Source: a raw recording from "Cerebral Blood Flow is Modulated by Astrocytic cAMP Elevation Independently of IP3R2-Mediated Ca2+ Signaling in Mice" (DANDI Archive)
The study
Astrocytes wrap brain blood vessels. The authors ask whether raising astrocyte cAMP changes vessel diameter, and whether calcium release through the IP3 receptor type 2 (IP3R2) is needed. bPAC, a bacterial enzyme that makes cAMP under blue light, is expressed in mouse cortical astrocytes by AAV.

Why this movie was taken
It is one of many recordings comparing bPAC mice with controls and IP3R2 knockouts; it was not chosen for its content. Female, 12 weeks, ketamine-xylazine anaesthesia; metadata list the Itpr2 line, but whether this animal is a knockout is unsure. Somatosensory cortex from above, one-photon macroscope. Albumin-mScarlet labels plasma, so vessels are bright; neither cAMP nor calcium is shown. Left: fluorescence. Right: smoothed change from the first 18 s (grey none, white brighter, black dimmer, ±5%). Bright lines on both walls mean widening, dark lines narrowing, one of each movement; slow even brightening may be bleaching. Blue light 18.9-19.9 s; dimming then is light leak. Excerpt of 119.2 s, 0.8 s per frame (4 raw frames averaged), sideways shifts corrected, broad brightness changes divided out. Scale not recorded.

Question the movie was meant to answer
Do surface vessels change diameter after the blue-light pulse, and if so which, in what direction, when and for how long?

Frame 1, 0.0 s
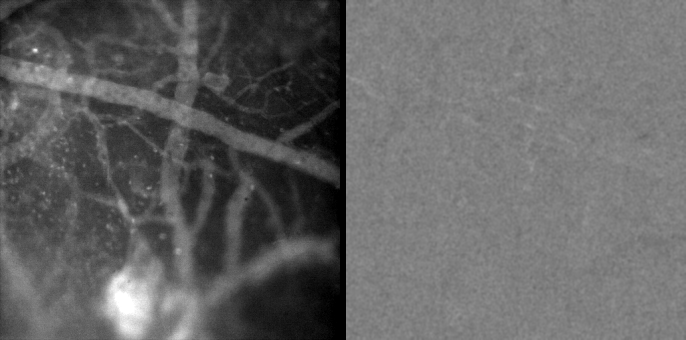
Plasma carrying albumin-mScarlet fills the pial vessels over somatosensory cortex, so each bright band is a lumen whose width can be followed. A wide trunk runs obliquely across the field and crosses another large vessel, with thinner branches between them. Which are arteries and which are veins cannot be settled from one frame. The distinction matters because arterial smooth muscle actively sets diameter, whereas veins mostly follow pressure passively. The scattered bright puncta may be perivascular or meningeal macrophages that have taken up albumin, and the intense blurred patch is perhaps pooled or leaked tracer; neither identity is shown here.

Astrocyte endfeet sheathe vessels entering the cortex and form the glia limitans beneath the pial ones, from where they can release vasoactive signals or alter potassium. A blue pulse at 18.9 s should make bPAC raise cAMP inside these astrocytes. If that reaches the muscle, arteries should change calibre; if it requires IP3R2 calcium release, a knockout should lose the response, though this animal's genotype is uncertain.

For now the vessels are at rest under ketamine-xylazine: the change map is nearly uniform, and the faint streaks near the crossing are too weak and patchy to indicate a real diameter change.

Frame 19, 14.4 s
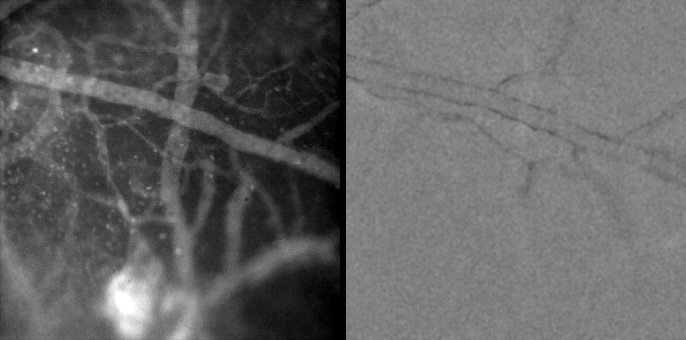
The oblique trunk and its side branches are changing calibre spontaneously, before any blue light, so astrocytic bPAC cannot be the trigger. After several quiet seconds the trunk widened by about 2% at 9.6 s, with faint bright lines on both walls, and held that width until 12.8 s. It then passed through its mean at 13.6 s, and by 14.4 s had narrowed to about 3% below it: both walls are now dark, as are branches on either side.

Matching lines on opposite walls argue against sideways movement, and a reversal completed within 1.6 s suggests active smooth muscle. The trunk is therefore probably an artery, whereas the large vessel it crosses stays silent, as expected of a vein; this largely settles the identity left open earlier. Simultaneous narrowing of trunk and branches suggests shared tone, perhaps through gap-junction coupling or a common nervous input. In other work, cortical arterioles oscillate near 0.1 Hz (vasomotion), but one swing does not establish a rhythm. A light response must stand out from this activity.

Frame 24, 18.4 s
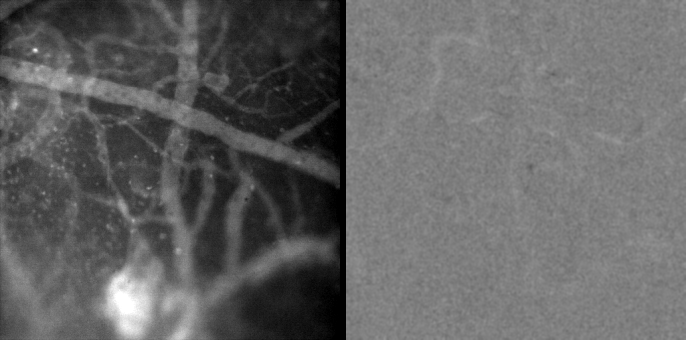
The trunk has relaxed back to about its resting calibre just before the light pulse. The dark lines on both its walls held until about 16.0 s and were mostly gone by 17.6 s, so the constriction lasted a few seconds and reversed without any astrocytic cAMP stimulus. Arterial smooth muscle probably contracted and let go, as in spontaneous vasomotion. The branches recovered less uniformly, one thin branch below the trunk dimming briefly around 17 s, so tone or filling is partly set locally.

A separate event involved a thin, winding vessel that crosses the trunk. Its whole visible length brightened between 15.2 and 16.0 s, then faded to a trace by 18.4 s. Because the entire lumen brightened almost at once, rather than paired wall lines appearing, it probably held more labelled plasma and fewer red cells, which exclude the tracer, for a moment; widening of so thin a vessel could look similar. This too preceded the light.

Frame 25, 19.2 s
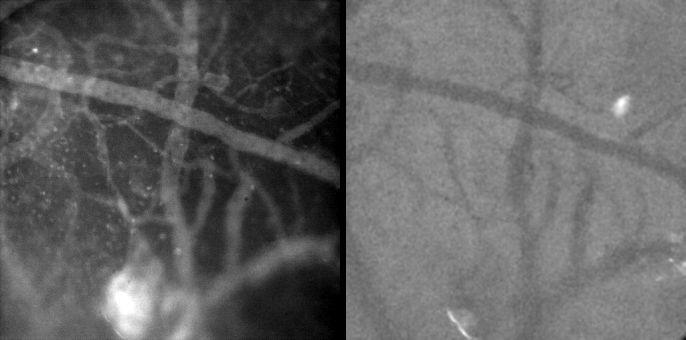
Blue light is now reaching the cortex, so any astrocytes expressing bPAC should be starting to turn ATP into cAMP, but the vessels show no calibre response that can be read yet. The probable artery, the large vessel it crosses and the smaller branches all dim together within one 0.8 s step, across the full lumen rather than along paired wall lines. Smooth muscle would not be expected to act on arteries and veins equally and this fast; stray blue light lowering vessel contrast explains it, along with the new bright spots away from the vessels.

A small diameter change could hide beneath this. In general, bPAC makes cAMP over seconds and its activity outlasts the light briefly, and any signal from the endfeet must still relax or contract the muscle. The useful starting point is therefore the near-resting trunk just before the pulse, and the test begins once the light is off.

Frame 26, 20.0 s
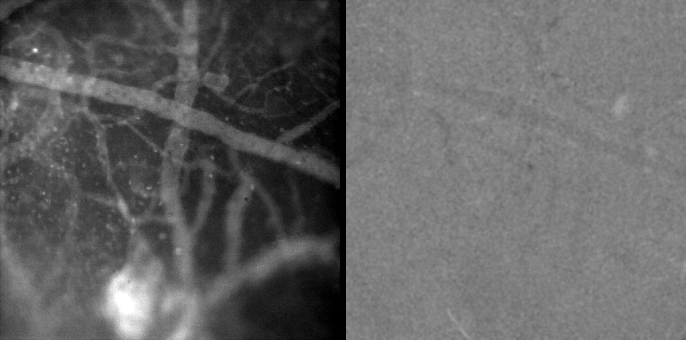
The vessels have come through the blue pulse at essentially their resting calibre, so one second of light has not yet produced a readable change in arterial tone. The dimming of the probable artery, the large vessel it crosses and the smaller branches has almost vanished within one 0.8 s step of the light going off. Recovery this fast and this uniform across vessel types supports stray light over muscle action. The slight dimness left in the trunk fits a last trace of that light, since the light-induced spots away from the vessels also linger faintly; its walls show no continuous matched pair of lines.

If these astrocytes express bPAC, their cAMP is probably still elevated, because in other work the enzyme stays active for some seconds after light. Any effect on arterial muscle would therefore come later, through slower steps that cannot be seen here. This near-flat state also means later wall changes will not be a carry-over from the constriction before the pulse.

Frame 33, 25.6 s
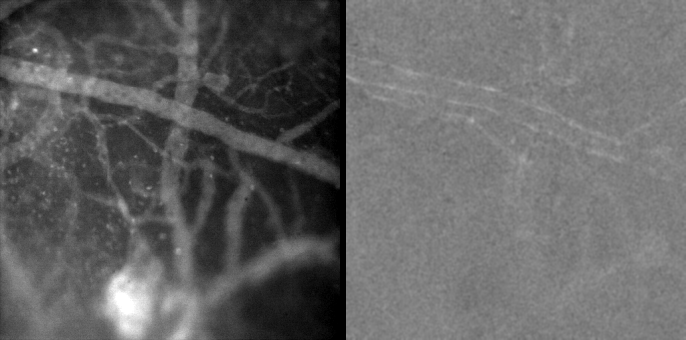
The probable artery is now dilating along its visible length, about 6 s after the blue pulse ended. It stayed near resting calibre through 21.6 s, showed isolated bright wall segments from 22.4 s, and by 24.8-25.6 s had nearly continuous bright lines on both walls, which sideways movement would not produce. The thin branch below the trunk brightens too and the side branch toward the edge of the field widens slightly, so tone is probably falling across the connected tree. The large crossing vessel shows only faint traces, which fits a passive vein.

The smooth muscle is probably relaxing. A lag of a few seconds suits astrocytic cAMP acting through intermediate steps, perhaps prostaglandins, adenosine or potassium, none of which is visible here. Vasomotion remains fully possible: the trunk is about 2.7% wider than its baseline, barely more than the 2% it reached before the light, and the side branch has widened less than it did then. Blue light alone also dilates surface arterioles, but not veins, in mice without light-sensitive proteins (PMC5290324), so one animal cannot implicate bPAC or IP3R2. Further growth and persistence are the next test.

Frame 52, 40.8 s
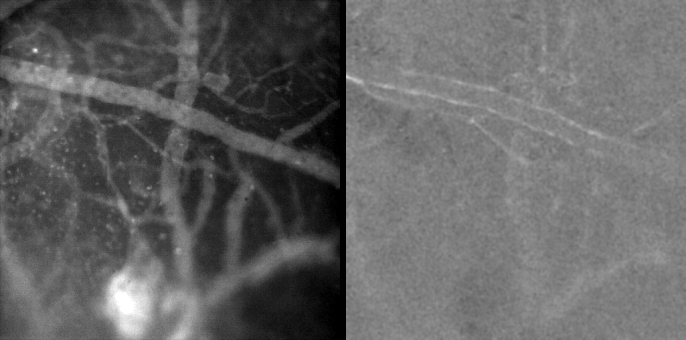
The probable artery has stayed dilated for the whole interval, so its smooth muscle is holding a lower tone rather than completing one brief vasomotor swing. The bright lines on both walls were patchy at 28.0 s, strengthened into nearly continuous pairs by 30.4 s and were strongest around 36.0-38.4 s. By 40.8 s they had weakened along the stretch past the side branch, perhaps the first local return of tone. The thin branch below the trunk stays bright and becomes more distinct late on, so relaxation probably extends into smaller arterioles.

A widening lasting over 15 s weakens the vasomotion explanation, since the pre-light swings reversed within seconds. It would fit astrocytic cAMP and its downstream signals outlasting the pulse, but slow drift in tone and a direct effect of blue light remain possible. The large crossing vessel gains only faint edges and diffuse brightness, perhaps passive venous filling or slow signal drift.

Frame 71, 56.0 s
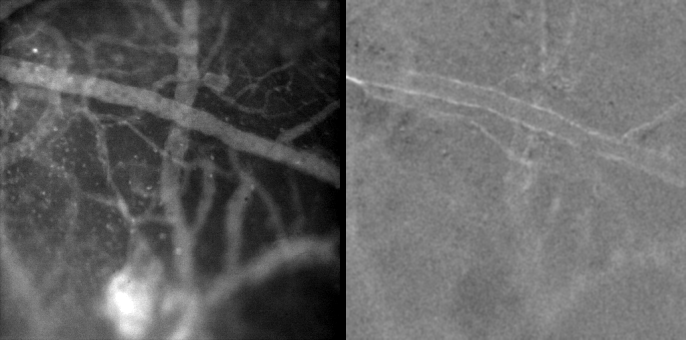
The probable artery is still dilated 36 s after the blue pulse, so its smooth muscle is holding a lower tone with no clear return to baseline. Both walls remain bright through 56.0 s, with the trunk about 3-5% wider than before the light; widening was greatest around 50 s, weakened around 53.6 s and then recovered, probably small vasomotor fluctuations on top of the sustained widening. The stretch past the side branch regained its wall lines by 43.2 s, so the weakening I called a possible return of tone was only transient.

The smaller branches stay involved: the side branch remains wider, and the thin branch below the trunk remains variably bright down to its meeting with the large crossing vessel. Probably the connected arterial tree is sharing the relaxation. The presumed veins show a diffuse, fairly steady brightness without paired wall lines, more like filling or slow signal drift than active dilation.

Separately, a curved vessel crossing the trunk brightened across its lumen at 41.6-42.4 s and again, more weakly, at 54.4-55.2 s. Plasma-rich, cell-poor blood passing through is likelier than muscle relaxation, because the whole lumen brightened at once.

Persistence of the arterial widening probably requires a lasting signal or slow muscle recovery; whether astrocytic cAMP supplies it cannot be read here, and slow anaesthetic drift remains possible.

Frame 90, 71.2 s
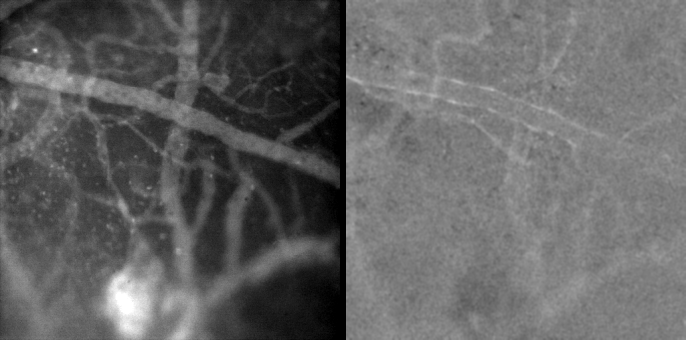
The probable artery briefly regained most of its resting tone, then dilated again, so its muscle is not fixed in a relaxed state. Both wall lines weakened at 58.4 s and nearly vanished at 60.8 s, when the trunk was less than 1% wider than its baseline, and then returned by 64.0 s. The side branch lost its widening with the trunk, but the thin branch below stayed bright through the trough and brightened further by 62.4 s, so smaller arterioles may not follow the trunk closely. Vasomotion large enough to almost cancel the widening probably rides on a lowered mean tone, and persistence is therefore weaker evidence for a lasting cAMP-driven signal. By 71.2 s the stretch past the side branch is close to baseline while the upstream walls remain wide, so tone now differs along the vessel.

Separately, the curved vessel crossing the trunk brightened across its lumen again at 68.8-69.6 s and had mostly faded by 71.2 s, when a thinner winding one brightened. As with the pre-light event, passing plasma-rich, cell-poor blood is likelier than muscle relaxation, and no light trigger is needed.

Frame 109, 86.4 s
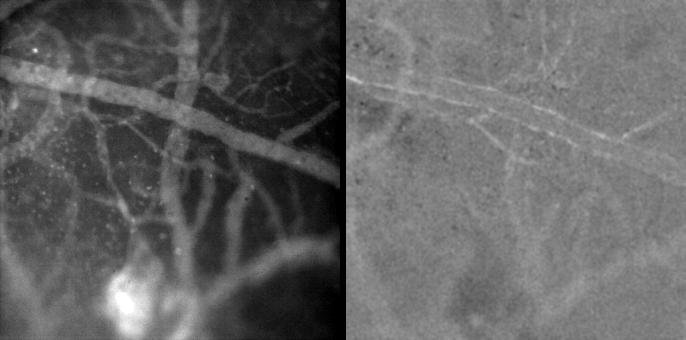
The probable artery stays dilated more than 66 s after the blue pulse, and this time without the near-complete return of tone seen around 60 s. The stretch past the side branch, close to baseline at 71.2 s, regained paired wall lines by 73.6 s. Widening was most continuous along the trunk around 78.4-81.6 s, peaking near 80 s at about 5.6%, as wide as it has been since the light, before easing to about 4%. The side branch followed. The thin branch below dipped slightly around 82 s and was brightest at 86.4 s, as the trunk eased, so smaller arterioles may adjust tone partly on their own, although changing plasma content could look the same. Relaxed mean tone with smaller local fluctuations still fits, but a lasting cAMP effect and slow anaesthetic drift remain inseparable here.

The thin winding vessel was brightest at 72.0 s, partly faded at 73.6 s, filled again at about 75.2 s and was nearly gone by 79.2 s; the curved one refilled weakly by 86.4 s. Such repeated whole-lumen flashes, while the trunk's walls barely change, support intermittent plasma-rich flow rather than muscle relaxation.

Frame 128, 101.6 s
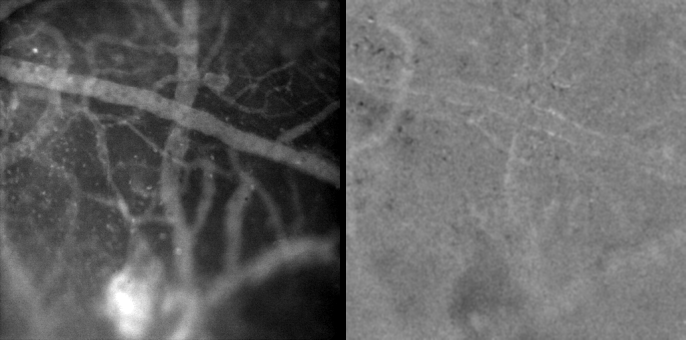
The probable artery has just passed through another trough of raised tone: its smooth muscle brought the trunk nearly back to resting calibre about 80 s after the blue pulse, and by 101.6 s it is already relaxing again. Dilation held near 4% until about 92 s, with continuous bright lines on both walls, eased to about 2.5% by 95.2 s and recovered to almost 4% at 97.6-98.4 s. It then fell to about 1.5% at 100.0 s, and the wall traces are beginning to return at 101.6 s. The side branch lost its widening at 100.0 s too, so constriction is probably shared across the connected tree. The thin branch below faded around 93.6 s, did not recover with the trunk and was faintest at 100.0 s, so it follows only loosely. The speed of the trough, like that near 60 s, fits vasomotion better than recovery from a light-evoked relaxation as its signals decline. No dark wall lines appear, so there is no sign of an undershoot.

The curved vessel brightened across its lumen from 91.2 s, most strongly at 95.2-98.4 s, and is still bright at 101.6 s, while the trunk went from wide to narrow to wide and back. Plasma-rich flow therefore probably now persists in it, independently of trunk tone. The large crossing vessel brightens along mainly one edge below the trunk by 99.2-101.6 s, which suggests a changing plasma stream rather than venous dilation.

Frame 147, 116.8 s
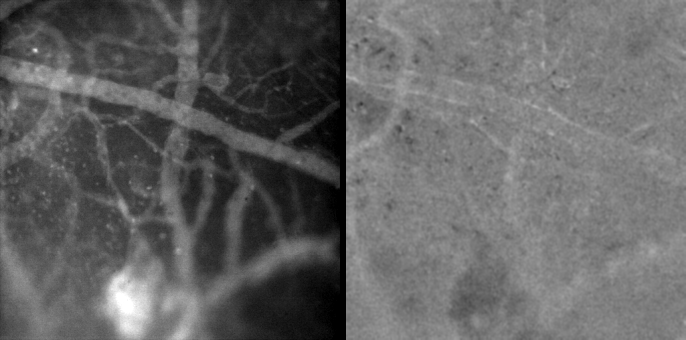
The probable artery dilated once more and then slowly regained tone, ending about 2.5% wider than its pre-light calibre. Continuous bright lines returned to both walls by 104.0 s and the trunk reached about 4% at 104.8 s, so the trough near 100 s was a brief vasomotor one rather than the start of recovery. Widening then eased from 106.4 s to a plateau of about 2-3% from 110 s, leaving broken wall traces by 112.0-116.8 s. Over most of the trunk both walls remain displaced outward, so the residue is probably true widening, though its size is no more than the swing seen before the light. The side branch widened and mostly narrowed again with the trunk. The thin branch below peaked at 103.2 s and about 111 s and had weakened by 114-117 s, so it still follows the trunk only loosely.

The curved vessel stayed bright across its lumen throughout, strongest at about 109.6 and 116.0 s, which fits continuing plasma-rich flow rather than separate fillings tied to the trunk's narrowing.

Overall, the arterial tree widened within seconds of the light and stayed mostly dilated for over a minute, with oscillations, while the presumed veins showed no clear widening. The late decline would fit fading cAMP-driven relaxation, but another trough, direct light effects and anaesthetic drift remain possible; IP3R2's role cannot be judged here.

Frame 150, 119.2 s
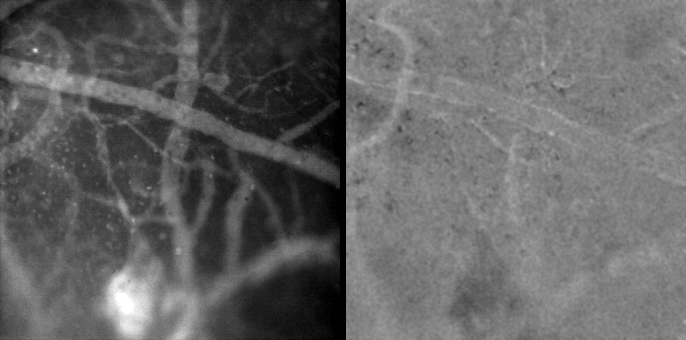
The probable artery ends the recording still slightly dilated, with no change since 116.8 s that stands out from its small fluctuations. The trunk has weak paired lines on both walls and stays about 2-2.5% wider than its pre-light mean, so movement is an unlikely explanation for the remaining signal, but the residue is no larger than the spontaneous widening before the light. The thin branch below stays faintly bright, so lower tone may persist there too. A settled return to baseline is therefore not shown within 99 s of the pulse.

The curved vessel remains bright across its whole lumen at 119.2 s, as it has without a break since about 91 s. That points to a lasting change in what it carries, probably more labelled plasma and fewer red cells, rather than to separate fillings paced by upstream vasomotion. The large crossing vessel brightens mainly along one edge below the trunk, which again suggests a changing plasma stream rather than venous dilation.

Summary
Arterial smooth muscle sets the calibre of pial arteries, while veins mostly follow pressure; astrocytes beneath and around these vessels can influence that muscle. The oblique trunk is probably an artery, judged by its behaviour. Before light it widened by about 2% (9.6-12.8 s), narrowed to about 3% below its mean (14.4 s) and had nearly returned to rest by 17.6-18.4 s, so its muscle was already active. During the blue pulse (19.2 s) all vessels dimmed together, from stray light, and by 20.0 s calibre was near rest. The trunk showed isolated bright wall segments from 22.4 s, had paired bright walls by 24.8-25.6 s and was about 4-5% wider from 30 s, with peaks near 38, 50 and 80 s (up to 5.6%). Its side branch and, more loosely, a thin branch below joined in. Dilation waxed and waned, nearly disappearing at 60.8 s (under 1%) and 100.0 s (about 1.5%) but returning within a few seconds each time. It eased after 106.4 s, and a paired widening of about 2% remained at 119.2 s. The large crossing vessel, probably a vein, showed no convincing widening.

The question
Partly answered. The probable artery and its branches dilated, starting about 2.5-6 s after light-off, and the artery stayed mostly wide for over 80 s with two brief near-returns to baseline. Paired wall lines at 25.6, 40.8 and 86.4 s show this, against near-flat walls at 0.0 and 20.0 s. At 25.6 s the widening barely exceeded the spontaneous one before light; its later size and persistence set it apart. Recovery was incomplete at 119.2 s, though the residue was within the range of the earlier spontaneous swings. Presumed veins showed no clear diameter change. The cause is not answered by this movie: cAMP was not measured, genotype is uncertain, and this is one pulse in one animal. Companion recordings lean towards bPAC: a second recording of this mouse and two other bPAC mice also showed lasting paired widening, while a control mouse given the same 1 s pulse showed none and another given 200 ms showed no clear one. Blue light alone can dilate surface arterioles (PMC5290324), so direct light effects, vasomotion and anaesthetic drift are weakened, not excluded, and IP3R2 is untested. Widening was not measured in micrometres.

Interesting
1. Two vessels crossing the trunk brightened across their whole lumens: the winding one at 15.2-18.4 s and 71-78 s, the curved one briefly at 41.6-42.4 and 68.8-69.6 s, then continuously from about 91 s to the end. Passing plasma-rich, cell-poor blood is moderately likely; no regular rhythm is present, and no fixed link to trunk calibre. Similar flashes occur in a control mouse, so they need no bPAC. Labelled red cells imaged at high speed would test it.

2. Dilation almost vanished twice, about 40 s apart, in trunk and side branch together. Slow vasomotion may ride on lowered tone, with the muscle remaining able to constrict. The troughs are clear, but two do not make a rhythm. Longer baselines, awake recordings and gap-junction block would test rhythm and coupling.

3. The thin branch below the trunk followed it only loosely, unlike the side branch: it was weak around 57-58 s while the trunk was wide, stayed bright through the 60.8 s trough, yet faded with the trunk at 100.0 s. Small arterioles may control tone partly independently. Confidence is low, because changing plasma content could mimic widening in a thin vessel. Two-photon diameter and flow measurements in both would separate these.

